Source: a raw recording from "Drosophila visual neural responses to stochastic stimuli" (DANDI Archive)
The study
The authors alter ion channel expression in single neuron types of the motion-detection circuit in the optic lobe of living Drosophila, to ask how the timing of excitatory and inhibitory inputs to the direction-selective T4 and T5 cells sets the speed tuning of motion detection. Mi1 is an excitatory medulla input to T4.

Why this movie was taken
It is one of many recordings collected to measure visual responses of individual cell types, in manipulated and control flies. This female fly overexpresses the potassium channel slowpoke in Mi1. Two-photon imaging (930 nm) of Mi1 axons with GCaMP6f, brighter when calcium rises. One fluorescence panel; scale not recorded. The session used visual stimuli, but what was shown during this clip, and when, is not stored. The clip is a 59.69 s excerpt from mid-recording (195 frames, each averaging 4 raw frames, about 0.31 s apart), so faster changes are blurred. Times assume 13 Hz; the series header says 3 Hz, taken to be an error. Frames appear already motion-corrected (black margins or jumps possible), were lightly smoothed, and have one fixed contrast. Horizontal stripes or uniform flicker are probably stray stimulus light. The clip was not chosen for its content and may be uneventful.

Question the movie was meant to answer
Does calcium fluorescence in these Mi1 axons change during the clip, and if so where, when and how locally?

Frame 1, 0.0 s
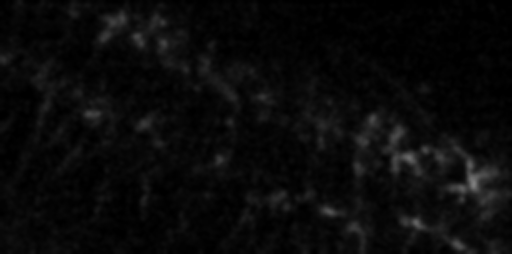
Mi1 neurons repeat once per column across the medulla, each carrying signals from one point in visual space. In other work, driving L1 lowers calcium in Mi1 layers 8 to 10 (PMC6079023), so a local brightening, which quiets L1, lets Mi1 depolarize; glutamate-gated chloride channels and GABA receptors elsewhere in the circuit both contribute (PMC6845231). Calcium then enters Mi1 terminals, and acetylcholine excites T4 dendrites in layer M10. T4 computes direction by comparing this input with neighbouring inputs of different timing, so the duration of the Mi1 response matters. Slowpoke is a BK channel opened by depolarization and calcium together; extra copies should hasten repolarization and shorten or shrink the calcium rise, though this clip has no control for comparison.

Here the Mi1 processes appear as small branched clumps, probably synaptic arbors, arranged in two uneven bands whose layers are not recorded, with faint thin neurites running between and below them, as expected for columnar axons cut obliquely by the imaging plane. GCaMP6f fluorescence is low through most of the arbors and strongest in a few varicosities and a branched terminal at one end of the field. That could mean higher calcium there, or simply more indicator or better focus. The population therefore looks dim and patchy, compatible with rest or weak activity; only change over time can separate calcium from anatomy.

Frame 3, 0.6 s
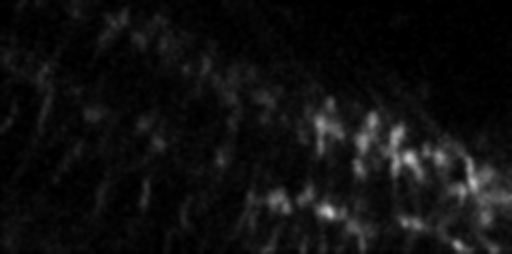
Mi1 neurons are now taking up calcium, most strongly in a group of neighbouring columns. GCaMP6f brightens across their adjacent arbors in both the upper band and the lower band beneath it. The rise is slight at 0.3 s and much stronger by 0.6 s, about fourfold in the inner-edge arbor of the group, which was almost invisible before. The arbors keep their outlines and positions, and tissue-free background barely changes, so calcium is the likeliest cause.

Mi1 columns in the other half of the field start to rise as well: their thin axons gain about three quarters of their starting signal by 0.6 s, although they remain much dimmer. Activity in both bands suggests that depolarization spreads along whole columnar axons, probably because L1 inhibition has lifted over a wide part of visual space. The branched terminal gains about half, so it takes part too. Clumps in the far upper band, by contrast, dim slightly, perhaps recovering from earlier activity. Overexpressed slowpoke has therefore not abolished calcium entry, but this sampling cannot show how it shapes the rise.

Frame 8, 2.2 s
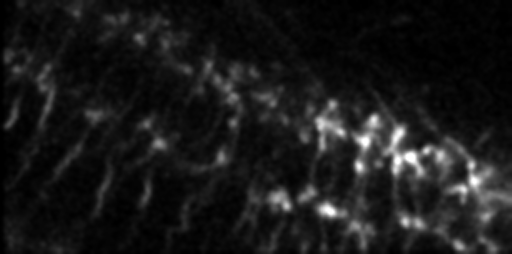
The active Mi1 group keeps its calcium high instead of recovering: GCaMP6f climbs further until about 1.2 s, then stays near that level through 2.2 s in both the upper arbors and the varicosities beneath them. GCaMP6f in neurons typically decays over a few hundred milliseconds, so calcium is probably still entering, driven by lasting depolarization or by repeated inputs blurred together here. Extra slowpoke evidently does not force a brief response, although without a control we cannot say whether it shortens or weakens it.

The branched terminal at the end of the field has doubled its signal, with the same timing as the group.

Mi1 columns in the quieter half respond as well: by 1.2 s their thin axons are about three times brighter than at the start, and they hold that level. Their absolute signal is small mainly because they start dim. The brief extra brightness at 2.2 s, shared with the active group, could be a short surge of drive or a moment of better focus. The fine oblique neurites that run into the upper arbors lag: they are only doubled at 0.6 s but fourfold by 2.2 s, as expected if calcium builds more slowly in these shafts than in the arbors.

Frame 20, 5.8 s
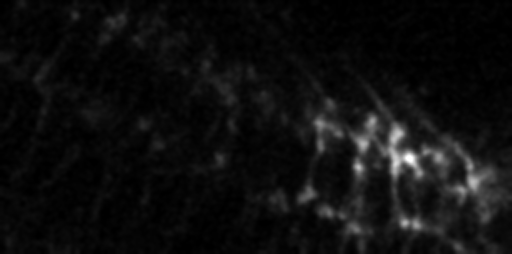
The active Mi1 group holds its signal for about three more seconds, then loses much of it within 0.6 s. Until about 5.2 s the same arbors and the varicosities beneath them stay bright with only small fluctuations, which fits sustained depolarization or repeated inputs better than one slowly decaying calcium transient.

By 5.8 s GCaMP6f drops most in the lower varicosities and the inner-edge arbors, while a few upper arbors stay bright. The quieter columns lead this fall: their thin axons lose most of their signal between 4.9 and 5.5 s and are back near their starting level by 5.8 s. They dim in place rather than sliding sideways, so a loss of drive shared by all columns, followed by rapid calcium clearance, explains the change better than movement does. A small focal shift could still add to it.

The fine oblique neurites remain distinct because they lag the arbors, being still about three quarters as bright as at 5.5 s. They therefore carry a slower calcium signal and are not a constant reference for focus.

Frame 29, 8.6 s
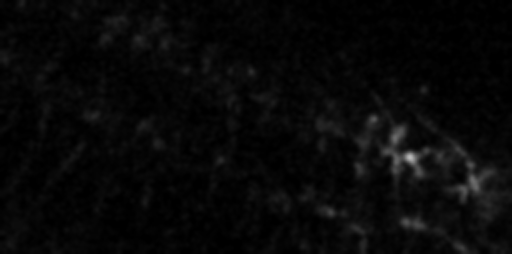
The Mi1 columns are now clearing calcium, at different speeds. GCaMP6f falls fastest between 5.5 and 6.5 s. The inner-edge arbors and lower varicosities have lost nearly all of their gain by about 7.1 s, so most terminals empty within two seconds of the first fall, not much slower than GCaMP6f should report. Both bands fall together, so the loss, like the rise, spans whole columns.

One central column is slower. Its varicosity, the axon below it and the fine oblique neurite entering it still hold a third or more of their gain at 7.1 s and keep dropping through 8.6 s. The varicosity's peak is clipped by the fixed contrast, but the axon and neurite are not, and they lag too, so the delay is real. This cell probably clears calcium slowly, carries more indicator to buffer it, or receives a longer drive; its bright resting signal would fit more indicator.

Throughout, the surviving arbors keep their shapes and positions, which supports falling calcium. Slowpoke would favour repolarization, but its contribution cannot be separated here.

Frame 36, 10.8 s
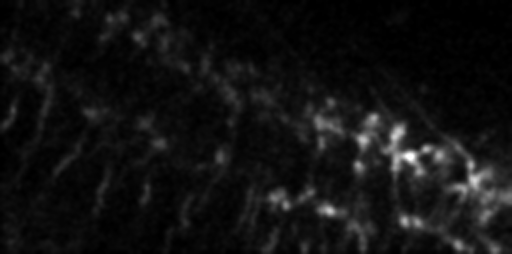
The same Mi1 group is taking up calcium again after about three seconds near baseline. GCaMP6f only fluctuates weakly until 10.2 s, then climbs at 10.5 s and more steeply by 10.8 s. The arbors that faded earlier refill in place, with the lower varicosities and the axons between the bands, so whole columns are recruited again. The quieter half joins at the same moment, its thin axons tripling between 10.2 and 10.8 s. The fine oblique neurites gain less and later, as they did the first time.

This onset comes roughly ten seconds after the first, and the same columns respond. A recurring visual input that releases these cells from L1 inhibition could explain that, but two onsets do not establish a rhythm. The return shows that the earlier fade was not bleaching.

Before this, at about 9.2 to 9.8 s, some far arbors brighten together with a varicosity, the thin axon beneath them and the branched terminal, while the main group stays low. These columns may have a weak response of their own, though a small tilt of the tissue is possible.

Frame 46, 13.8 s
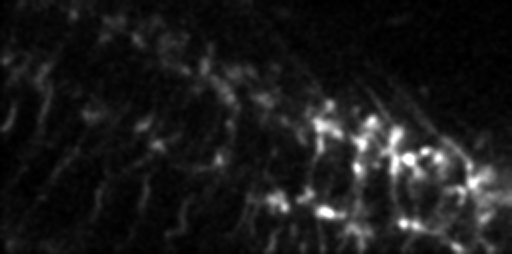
The second Mi1 response has become a plateau, with calcium entry probably renewed partway through. GCaMP6f climbs until about 11.4 s and stays high through 12.3 s. It sags modestly in the upper arbors at 12.9 and 13.2 s, then recovers by 13.8 s to somewhat above its earlier level, in the same arbors, the lower varicosities and the axons joining them. Holding calcium up for some three seconds again implies continuing or repeated drive, as in the first episode. The sag could be a brief lapse in that drive, but it is small enough that movement could explain it.

The quieter Mi1 columns hold a plateau at the same time: their thin axons stay at roughly three to four times their resting signal. The drive therefore reaches columns across most of the field. The main group differs in brightness, and in its inner-edge arbors also in relative gain.

The fine oblique neurites double again between 10.8 and 13.8 s while the arbors are already near their plateau, so they follow with a slower calcium rise.

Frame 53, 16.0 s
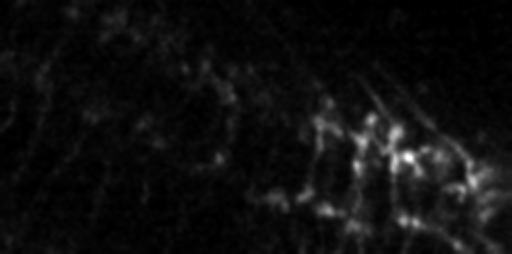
The second Mi1 response holds for about another 1.5 s, then ends as calcium begins to clear. GCaMP6f creeps up to its highest level yet at 15.1 to 15.4 s, falls clearly by 15.7 s and further by 16.0 s. The inner-edge arbors and lower varicosities lose most, while the central varicosity and the fine oblique neurites entering the arbors stay distinct, as expected from their slower decay in the first episode. A drop over some 0.6 s fits GCaMP6f after calcium entry weakens.

The quieter columns fade at the same time and just as quickly, their thin axons losing more than half of their signal between 15.4 and 16.0 s. The first episode ended with this same pattern, so all these columns share the timing of the response.

Both episodes lasted about five seconds, and both onsets and declines are about ten seconds apart. That timing suggests alternating visual input, with L1 inhibition of Mi1 perhaps returning now, although two cycles without a stimulus record cannot prove it.

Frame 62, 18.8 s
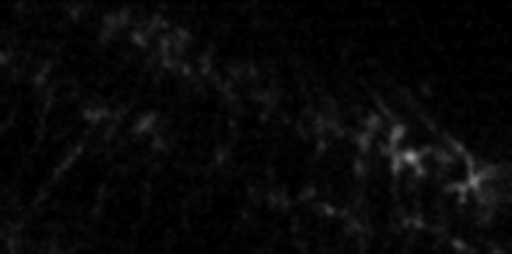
The Mi1 group keeps clearing calcium, quickly in most columns and slowly in one, as after the first response. GCaMP6f fades first in the inner-edge arbors and lower varicosities, which are almost lost by 16.9 to 17.2 s, within about two seconds of the first fall. The central varicosity, its axon and the fine oblique neurites hold on longer and are still falling at 17.8 s. Only that column clearly outlasts what GCaMP6f's own decay would give, so slow clearance, more indicator or residual drive must be particular to it. Nearly all structures dip together at 18.8 s, so movement may contribute there.

Some far Mi1 arbors, with a varicosity and the thin neurite beside them, brighten near 18.5 s and partly persist at 18.8 s, while the active group stays low. Similar far columns brightened at 9.2 to 9.8 s, also late in the quiet period. Whole columns light up without neighbouring structures fading, so a weak response of their own is likelier than a focal shift, and they may view another patch of visual space. They also join the main response, so this is an addition to it.

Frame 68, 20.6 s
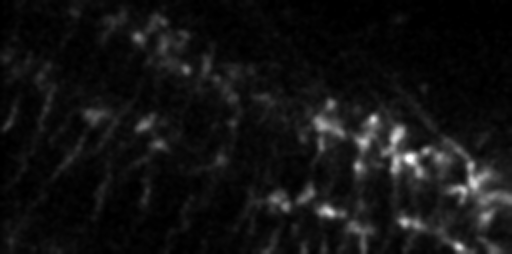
The same Mi1 columns start a third round of calcium entry. GCaMP6f stays near baseline, with a shallow dip at 19.7 s, edges up at 20.3 s, then jumps by 20.6 s in the upper arbors, the lower varicosities and axon segments below them. The inner-edge arbors, nearly lost before, refill in place. The quieter columns rise with them, their thin axons doubling between 20.0 and 20.6 s. The fine oblique neurites gain little yet, as at earlier onsets, because their calcium builds more slowly.

Three onsets now fall about ten seconds apart, each after several seconds of low signal. Such regularity makes a repeating visual stimulus, lifting L1 inhibition on each cycle, much more likely than spontaneous activity, and the cells evidently recover enough between cycles to respond again.

The far arbors, with a far varicosity and thin axon, brighten from 20.0 s, slightly before the main jump. The same structures had brightened at 18.5 s and faded by 19.7 s. Their varying visibility could owe something to focus, but a weak, separately timed response in these far columns remains the simpler reading.

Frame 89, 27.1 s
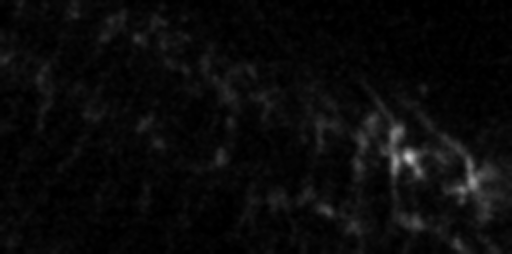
The Mi1 columns sustain their third calcium plateau for about five seconds, then clear it. GCaMP6f dips across the field at 21.2 s and again at 24.9 s but recovers each time, and it is still high at 25.5 s. It is clearly lower by 25.8 s and near baseline in most arbors by 27.1 s. The inner-edge arbors and lower varicosities fade most, while the central varicosity, its axon and the oblique neurite entering that column keep part of their signal, again clearing more slowly.

The quieter half loses its signal on the same schedule, its thin axons falling to about a quarter between 25.5 and 26.8 s. The far arbors are later: they are still bright at 25.5 to 25.8 s, when the active group is already falling, and fade only afterwards, so their input may be timed differently.

Three declines now follow their onsets by about five seconds, strengthening the case for alternating visual drive, with L1 inhibition probably returning each time. The lasting plateau suggests that extra slowpoke does not progressively shut off calcium entry during the drive, but its effect on amplitude or timing remains unknown.

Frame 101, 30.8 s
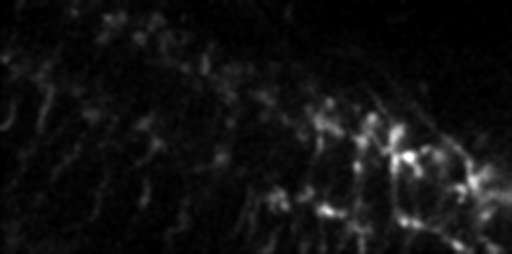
The same Mi1 columns begin a fourth round of calcium entry after about three seconds near baseline. GCaMP6f reaches its lowest level around 28.3 to 28.9 s and recovers only slightly by 30.2 s. It then jumps at 30.5 s and further by 30.8 s in the upper arbors, the lower varicosities and the axons joining them. The nearly lost inner-edge arbors refill in place. Both bands rise within the same 0.6 s, as expected if depolarization reaches the whole axon, although this sampling cannot show which leads.

Four onsets now recur about every ten seconds, so a periodic stimulus releasing L1 inhibition is the best explanation. The central varicosity is still elevated until about 28 s from its slow decay, yet it also brightens clearly, so it takes part in the response.

The fine oblique neurites have already doubled by 30.8 s but remain faint, so they carry calcium too. In the quieter half, thin axons gain more than twofold and several varicosities and arbors rise with them, starting at 30.5 s. That shared timing points to calcium entry in these columns, with focus at most a minor contributor.

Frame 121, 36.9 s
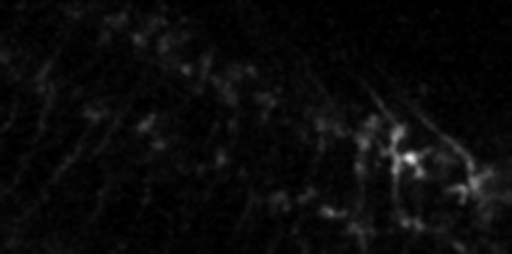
The Mi1 columns complete their fourth calcium plateau and are clearing it again. GCaMP6f reaches plateau by 31.7 s, fluctuates around that level, with equal peaks at 33.5 to 34.2 s, and is still high at 35.4 s. It falls clearly by 36.0 s and nears baseline in many arbors by 36.9 s. The drop again begins about five seconds after the onset, as expected if each visual cycle releases and then restores L1 inhibition. The plateau does not decline while the drive lasts, so there is no sign of adaptation.

The inner-edge arbors and lower varicosities lose most, in both bands, while the central varicosity and its axon stay distinct because they clear more slowly. The oblique neurites entering the arbors follow that slow course: they have lost only about a fifth at 36.0 s and roughly 40 percent by 36.9 s.

In the quieter half, arbors and thin axons brighten by 31.7 to 32.9 s and fade with the main group. Their synchronous rise and fall is best read as calcium entry shared across columns. The far upper arbors peak within the plateau, near 33.2 s, less regularly than the rest.

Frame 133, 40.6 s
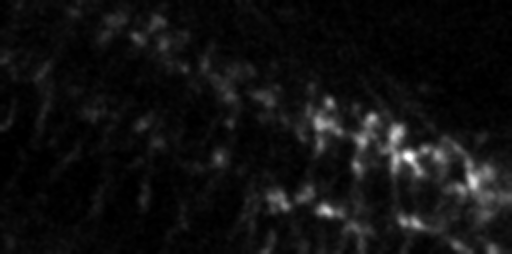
The same Mi1 columns take up calcium for a fifth time, after their previous response has run down almost completely. GCaMP6f drifts lower and is near its minimum by 39.4 to 40.0 s, then jumps within 0.6 s in the upper arbors, the joining branches and the lower varicosities. The inner-edge arbors, almost lost, refill in place. A slight rebound at 38.8 s reverses by 39.4 s; it appears in both halves of the tissue but not in tissue-free background, so movement or brief weak activity explains it better than stray light.

This onset again falls about ten seconds after the last, fitting periodic release from L1 inhibition. Entry is abrupt, as expected if calcium channels open quickly on depolarization, whereas only the central column has a long tail after each plateau.

The oblique neurites are still faint because they rise later than the arbors. Far upper arbors brighten modestly at the same moment. Thin axons in the quieter half have gained well over half by 40.6 s and some varicosities more, but they trail the main group slightly, so their columns seem to be recruited a little later in this cycle.

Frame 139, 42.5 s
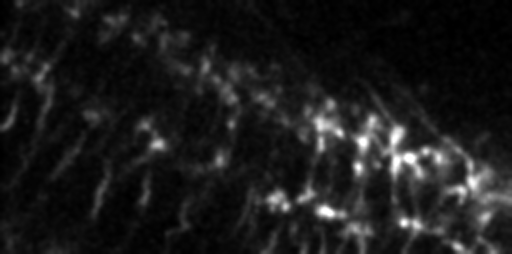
The Mi1 columns hold their fifth calcium plateau, with entry still slightly ahead of clearance while the visual drive lasts. After a slight dip at 40.9 s, GCaMP6f creeps upward through 42.2 s in the upper arbors, the lower varicosities and the axons joining them. At 42.5 s it steps up further in the same places.

The quieter half climbs throughout: its thin axons double between 40.6 and 42.2 s, about a second behind the main group in this cycle, and the varicosities beside them follow. That steady rise fits calcium entry in these columns, recruited later than at earlier onsets. The oblique neurites also rise gradually from about 41.2 s, the same slow calcium build-up as in previous responses.

The last step is shared by the whole field, including the far upper arbors, whose gain at 40.6 s had lapsed by 40.9 s. A sudden increase so widespread could be a brief surge of drive, or a moment of better focus or steadier tissue on top of the calcium already present.

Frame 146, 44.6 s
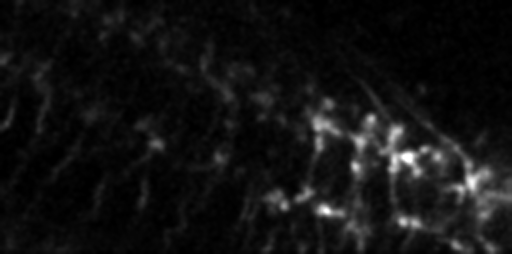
The Mi1 columns stay calcium-loaded four seconds into the fifth response, and the plateau flickers. GCaMP6f drops modestly from 42.5 to 43.1 s in the upper arbors and lower varicosities, regains most of that at 43.4 s, eases by 44.0 s, recovers a little and slips again in the upper arbors at 44.6 s. The central varicosity stays near its peak, though its brightest spots are clipped by the fixed contrast and may hide losses.

Thin axons and varicosities in the quieter half follow some of the same ups and downs, losing their 42.5 s gain by 43.1 s and regaining much of it at 43.4 s. Fluctuations shared this widely could be brief lapses in a common drive blurred by the averaging, or small tissue movements; the movie cannot tell which.

The signal remains about three to four times baseline, and earlier responses fell only about five seconds after onset, so the drive has probably not yet ended. Nothing here requires mild adaptation, calcium-channel inactivation or potassium currents including slowpoke, although all could contribute to such dips.

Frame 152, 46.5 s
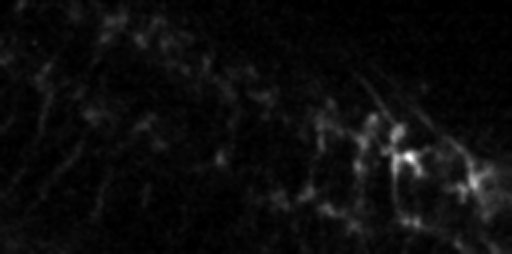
The Mi1 columns reach the end of their fifth calcium plateau, and clearance now outpaces entry. GCaMP6f recovers from 44.9 s, stays high through 45.5 s, then falls at 45.8 s and keeps falling through 46.5 s. The dip at 44.6 s was therefore only momentary.

The inner-edge arbors and their lower varicosities lose most, while the central varicosity and the axon below it persist, clearing more slowly as after earlier responses. The fine oblique neurites follow the same slow course. Thin axons in the quieter half fall with the fast arbors, halving between 45.5 and 46.2 s, so the drive ends for them too. The decline again starts about five seconds after onset, as expected if L1 inhibition returns on each visual cycle.

Far upper arbors sharpen from about 44.9 s, are brightest at about 45.8 s when the main group is already falling, and at 46.5 s remain clearer than at 44.6 s. A nearby varicosity peaks late with them. They did much the same at 25.5 to 25.8 s, so these columns probably receive differently timed input, although some focal shift remains possible.

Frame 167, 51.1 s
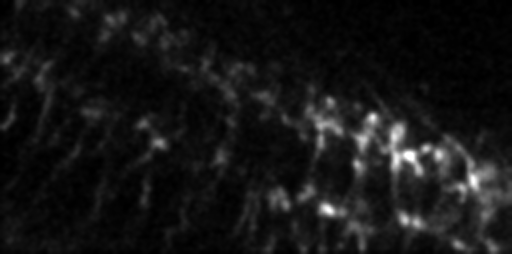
The same Mi1 columns take up calcium for a sixth time, after clearing most of the fifth response. GCaMP6f falls quickly until about 47.1 s in most arbors, with the central column still declining until about 48.6 s, and stays low through 49.5 s. It edges up by 50.5 s, then jumps at 50.8 s and further by 51.1 s in the upper arbors, the lower varicosities and the axons joining them. The almost lost inner-edge arbors refill in place, and the small varicosities beyond the central one reappear. This onset again comes about ten seconds after the last, as expected if each visual cycle lifts L1 inhibition. The strong refilling gives no obvious sign of failing responsiveness.

The oblique neurites have risen by well over half at 51.1 s but trail the arbors, as usual. In the quieter half, a varicosity and several thin axons brighten together with the main group: the axons more than double between 50.5 and 50.8 s. Their columns therefore share this calcium entry from its start, with a focal shift contributing at most a little where axon segments newly appear.

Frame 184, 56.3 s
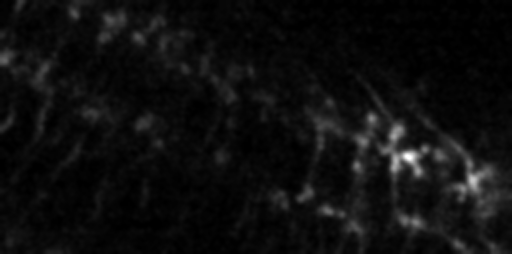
The Mi1 columns complete their sixth calcium plateau and start clearing it, again about five seconds after onset. GCaMP6f rises a little further by 52.0 s, drops back at 52.3 s and, after a second dip at 53.5 s, stays high through 55.4 s. By 56.3 s it has fallen sharply in the inner-edge arbors and the lower varicosities of both nearby columns, while the central varicosity keeps much of its signal.

L1 inhibition probably returns, ending calcium entry throughout these axons. The fine oblique neurites remain distinct because they clear slowly, and the far upper arbors are late to fade again. Thin axons in the quieter half fall together with the fast arbors, so the end of the drive is shared. By contrast, the 53.5 s dip also dims the far arbors and many thin axons, then reverses, so movement or a brief shared lapse in drive could explain it.

In the quieter half, the varicosity that brightened at 51.1 s dims to a third by 52.3 s and recovers fully by 54.2 s, whereas the thin axons beside it stay bright. That varicosity flickers, probably through focus, but its columns as a whole keep a raised calcium signal.

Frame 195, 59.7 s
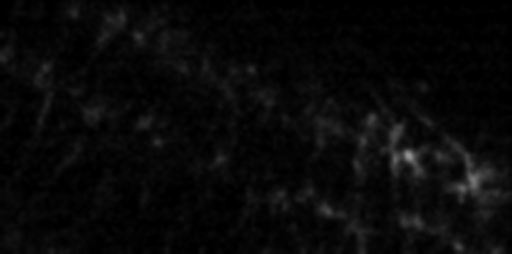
The Mi1 columns run down their sixth response, and calcium clearance keeps outpacing entry until the clip ends. GCaMP6f drops quickly through 57.5 s in the inner-edge arbors, their joining axons and the lower varicosities, then drifts lower with small fluctuations. The central varicosity and its axon dim more slowly but clearly, so their signal after each plateau was largely lingering calcium and not only resting fluorescence. Only this column has a tail that clearly outlasts GCaMP6f's usual decay, which points to slow clearance, extra indicator or residual drive in that cell.

The fine oblique neurites fade along the same slow course, and thin axons in the quieter half empty with the fast arbors. Far arbors and a thin axon dim by 57.5 s and partly return by 59.1 s without the main group, as in some earlier quiet periods, so a weak response of their own is likely, although focus could contribute.

Six responses about ten seconds apart, in the same columns, make periodic visual drive the likeliest cause. Without controls, slowpoke's effect on their size or duration remains unknown.

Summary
Mi1 neurons carry local brightness signals through the medulla to T4. In other work, brightening quiets L1, whose activity lowers Mi1 calcium (PMC6079023), so Mi1 depolarizes and calcium enters its terminals; glutamate and GABA receptors in the circuit both contribute (PMC6845231).

Here Mi1 columns filled with calcium six times, beginning near 0.5, 10.5, 20.3, 30.5, 40.3 and 50.7 s, a period of 10.0 s. Each time, GCaMP6f reached half its plateau within a second in upper arbors, lower varicosities and the axons between them, stayed high for about five seconds, then fell. Most arbors lost some 95 percent of their gain within two seconds; one central column took three to four.

Periodic visual drive is the likeliest cause. Another slowpoke fly from the series also alternated about every ten seconds. The sixth response remained strong, so neither bleaching nor adaptation was obvious. Extra slowpoke allows sustained calcium, but its effect on amplitude or duration is unknown: the control clip we saw had no such cycle, so stimuli are not matched.

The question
Yes, calcium fluorescence changes, repeatedly and across most of the field: it is low at 0.0 s, high at 42.5 s and low again at 28.9 and 59.7 s. The main group of adjacent columns is brightest, and its inner-edge arbors gain most, about six- to eightfold. The quieter half follows the same timing, its thin axons and many varicosities rising about two- to sixfold from a dim baseline; the far upper arbors change least, usually about twofold or less, and less regularly. Arbors keep their places, and tissue-free background hardly changes, which argues against movement or light as the main cause. The fine oblique neurites also cycle, roughly two- to threefold, but rise and fall later than the arbors.

Stimulus locking, millisecond kinetics and slowpoke's effect remain unanswered.

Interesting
1. Mi1 calcium forms flat plateaus. In other work, a five-second flash gives Mi1 an early peak that decays within two seconds to a lower plateau (PMC6845231). No such early peak appears here, and late plateau is at least as high as early. Repeated flicker or motion blurred by frame averaging could explain this, or altered Mi1 excitability. I am confident of the plateau, not its cause. Single light steps imaged faster, with genetic controls and voltage imaging, would separate these.

2. The central varicosity, its axon and the oblique neurite entering the same column lose calcium later than neighbouring arbors, after every response. Clipping affects only the varicosity, so the delay is real. That cell may clear calcium slowly, receive longer drive or hold more indicator, as its bright resting signal hints. A calcium-insensitive red marker and normalized decay times would test it.

3. Some far columns, each with arbor, varicosity and axon, brighten between responses, as at 9.5, 18.5 and 59.1 s, and stay bright late, as at 25.8 and 45.8 s. They may view a different part of the stimulus; focus is a weaker explanation. Receptive-field mapping and imaging several depths would decide.

